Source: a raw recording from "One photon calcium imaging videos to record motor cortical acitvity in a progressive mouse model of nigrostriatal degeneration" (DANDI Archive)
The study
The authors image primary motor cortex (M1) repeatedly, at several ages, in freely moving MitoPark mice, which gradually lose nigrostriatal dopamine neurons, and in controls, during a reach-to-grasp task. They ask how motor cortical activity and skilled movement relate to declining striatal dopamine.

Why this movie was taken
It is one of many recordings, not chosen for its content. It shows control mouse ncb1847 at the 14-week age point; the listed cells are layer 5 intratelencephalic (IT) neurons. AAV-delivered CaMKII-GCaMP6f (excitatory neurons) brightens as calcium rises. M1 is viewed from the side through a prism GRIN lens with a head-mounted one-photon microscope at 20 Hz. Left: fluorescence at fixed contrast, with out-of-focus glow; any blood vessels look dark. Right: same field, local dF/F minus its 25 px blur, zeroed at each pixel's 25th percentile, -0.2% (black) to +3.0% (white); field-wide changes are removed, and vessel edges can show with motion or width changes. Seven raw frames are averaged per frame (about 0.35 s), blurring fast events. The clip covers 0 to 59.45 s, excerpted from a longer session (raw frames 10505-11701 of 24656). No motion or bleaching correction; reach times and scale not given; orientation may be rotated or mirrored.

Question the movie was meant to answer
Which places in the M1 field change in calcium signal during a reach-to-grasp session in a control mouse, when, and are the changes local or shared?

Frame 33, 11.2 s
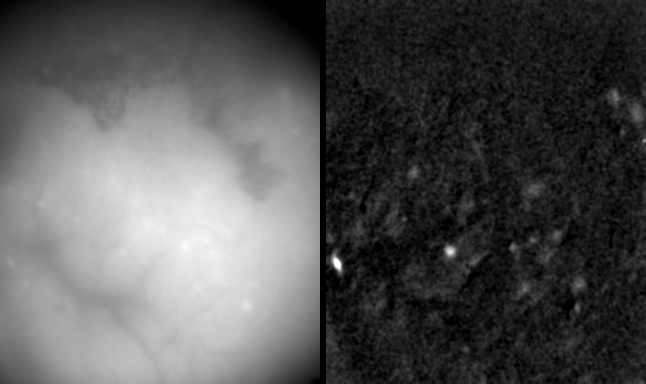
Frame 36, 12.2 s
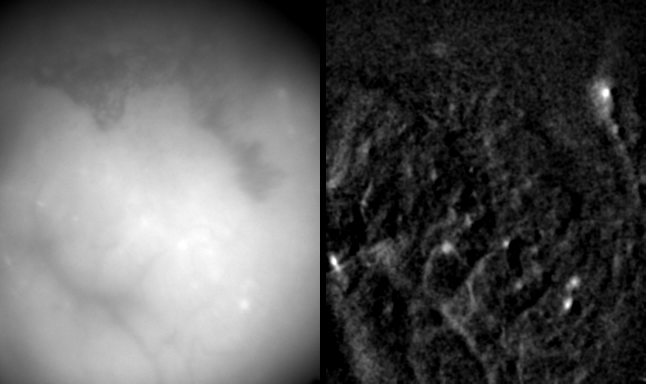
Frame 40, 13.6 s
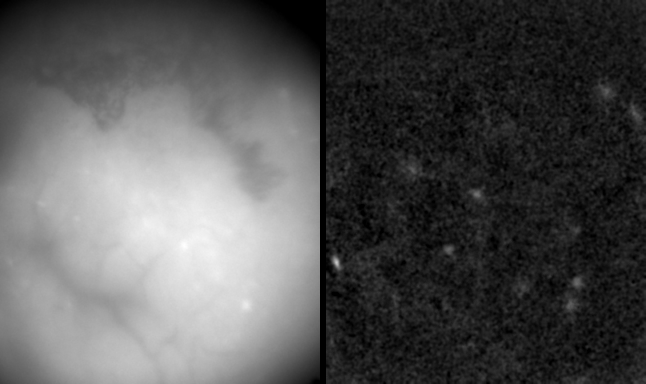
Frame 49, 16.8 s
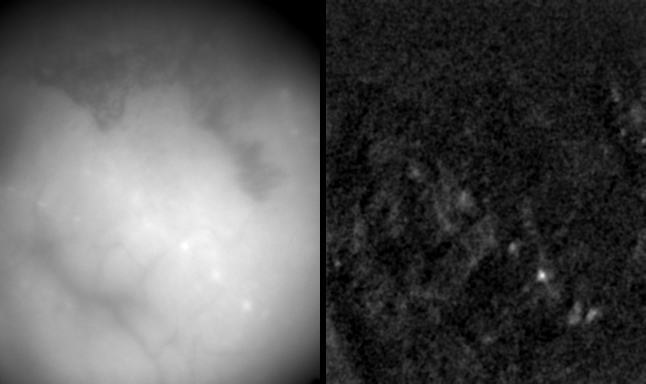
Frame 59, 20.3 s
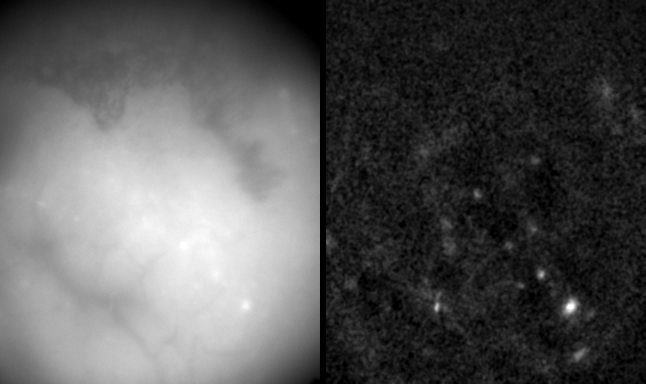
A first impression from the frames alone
Much of the ensemble active at 8-12 s appears to be recruited again at 28-32 s, in a different order. About six sources visible from 8.4 to 11.9 s seem to reappear at the same sites from about 28.3 to 32.2 s, and several are weak or absent between (15.0, 18.5, 23.8 s). The order differs: first the central neighbour (about 8.4-8.8 s), then the edge cell (9.5 s), then the cell between (10.5 s). Later the cell between leads (28.3 s), the edge cell follows (about 29.7-31.5 s) and the neighbour comes last (31.5-32.2 s). The notes treated each bout as a new set of cells. Reuse of one group could mean a recurring behavioural phase or input with no fixed sequence. In other cortical recordings ensembles recur. Here two occurrences in one minute could be chance, and matching was by eye.

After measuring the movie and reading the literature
Some motor-cortex cells light up twice, possibly by chance
Six spots in one mouse's motor cortex that lit up around 6-12 seconds lit up again around 28-32 seconds, but with only two bouts in one minute we cannot tell a true repeating group from chance, nor say whether the order was kept or changed.

The first reader saw about six sources active near 8-12 s return near 28-32 s in a different order, and suggested a reusable group with no fixed sequence. The deciding tests, alignment to reaches and a search of the whole session, cannot be run on this excerpt. The test that can be run, correcting for having chosen the two windows, does not reach significance.

What is seen: all six named sites are active in both bouts. Three (left edge, between, central neighbour) are securely the same cells, within 0.6 px and with patch correlations of at least 0.97; the other three are likely. Signals rise fast and decay over seconds. Displacement outside the bouts predicts at most 0.14% against 0.5-3.9% measured, so motion is an unlikely source. Averaging seven frames blurs onsets to 0.35 s and the display subtracts field-wide glow, but neither would place light at the same cell twice. The excerpt does matter: one minute gives only two bouts. Excerpting and hand-picking can create apparent recurrence.

How many are shared: of 36 automatically found sources, 7 start in bout 1, 9-10 in bout 2 and 5 in both. Four of those five are on the reader's list. Against circular shifts, p is 0.001-0.023 uncorrected. Allowing any window pair, p is 0.12-0.59 with event counts and 0.07 with amplitudes. Power is poor (0-3 of 20 injected ensembles of 4-8 cells, or 11 of 20 at 5 or 7 cells with amplitudes), so this does not exclude a real group.

Order is undetermined. Largest peaks differ (tau 0.07). First onsets mostly agree (tau 0.69-0.84), because the neighbour and 'between' cells start before the stated first window and the neighbour has a small early event in the second. Yet agreement is not significant with five or four sites, and event-based rank correlation was -0.3 at two settings and positive at two.

The two bouts share the clip's most negative lateral displacement, hinting at a similar posture. That was noticed afterwards, disappears without the six cells and appears in one of five other movies. Cause and behaviour are untested.

The source-paper passages I read report pairwise coactivation and reach clusters, not this. The nearest opened paper, PMC10601372, already shows M1 L5 IT cells re-engaged by the same movement. What is left is a two-bout example in one freely moving mouse, about as likely chance as recurrence.

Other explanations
1. Chance overlap plus window picking (about 0.5). For: corrected p 0.07-0.59; non-shared cells in both bouts; several cells fire at other times. Against: uncorrected p 0.001-0.023; matched displacement.
2. Recurring state with NO fixed order, the reader's version (about 0.2, within a). For: largest-peak order differs (tau 0.07-0.14), Spearman -0.3 at two event settings. Against: first onsets agree more (tau mostly 0.69-0.84).
3. Recurring state with a kept onset order (about 0.1, within a). For: the same tau values. Against: not significant with five or four sites; 'between' and neighbour swap.
4. Motion or focus (below 0.05). For: both bouts share a -0.3 px displacement; the hazy site is up 0.45% in the negative-shift last frame, although 'between' also rises there. Against: regression outside the bouts predicts at most 0.14% at -0.4 px against 0.5-3.9%; the bright sites are near zero in frames 125-130.
5. Different cells at one pixel. Rejected for 3 of 6 (r at least 0.97); possible for lower flank; the second flank site (307,250) does not match (r 0.23).
6. Reach-locked firing. Not testable here.

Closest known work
Nearest opened: PMC10601372 (passages): L5a IT neurons in mouse forelimb M1 stably encode a lever pull; a fraction have consistent peak times and high trial-to-trial correlation, others vary. Same: IT cells, M1, same cells re-engaged. Differs: head-fixed, two-photon, known movement times, many trials. What is left as new: only a two-bout example in a freely moving prism-lens recording, without behaviour; no new principle.
PMC9620742 (opened, passages): L5B IT and PT cells in push/pull movements, almost half of IT cells movement-specific; head-fixed, trial-based.
PMC8376248 (opened, passages): spontaneous and evoked ensembles in visual cortex L2/3, many stable over weeks; different area, layer and method.
PMC13252005 (source paper, opened, passages): pairwise coactivation and reach clusters only.
PMC2580731 (abstract only): recruitment order in cultured cortical networks.

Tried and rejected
Regressing shifts out of every pixel distorted traces (the two bouts share a displacement) and gave 78 noisy sources; replaced by registration with interpolation over 30 high-motion frames. Second flank site (307,250) dropped: r 0.23, dominated by a neighbour and motion. Source at (140,317) follows displacement, dropped. Cross-age cell matching failed. A general displacement-similarity link failed across movies. My own first claim, a nearly conserved order, was withdrawn after the robustness test.

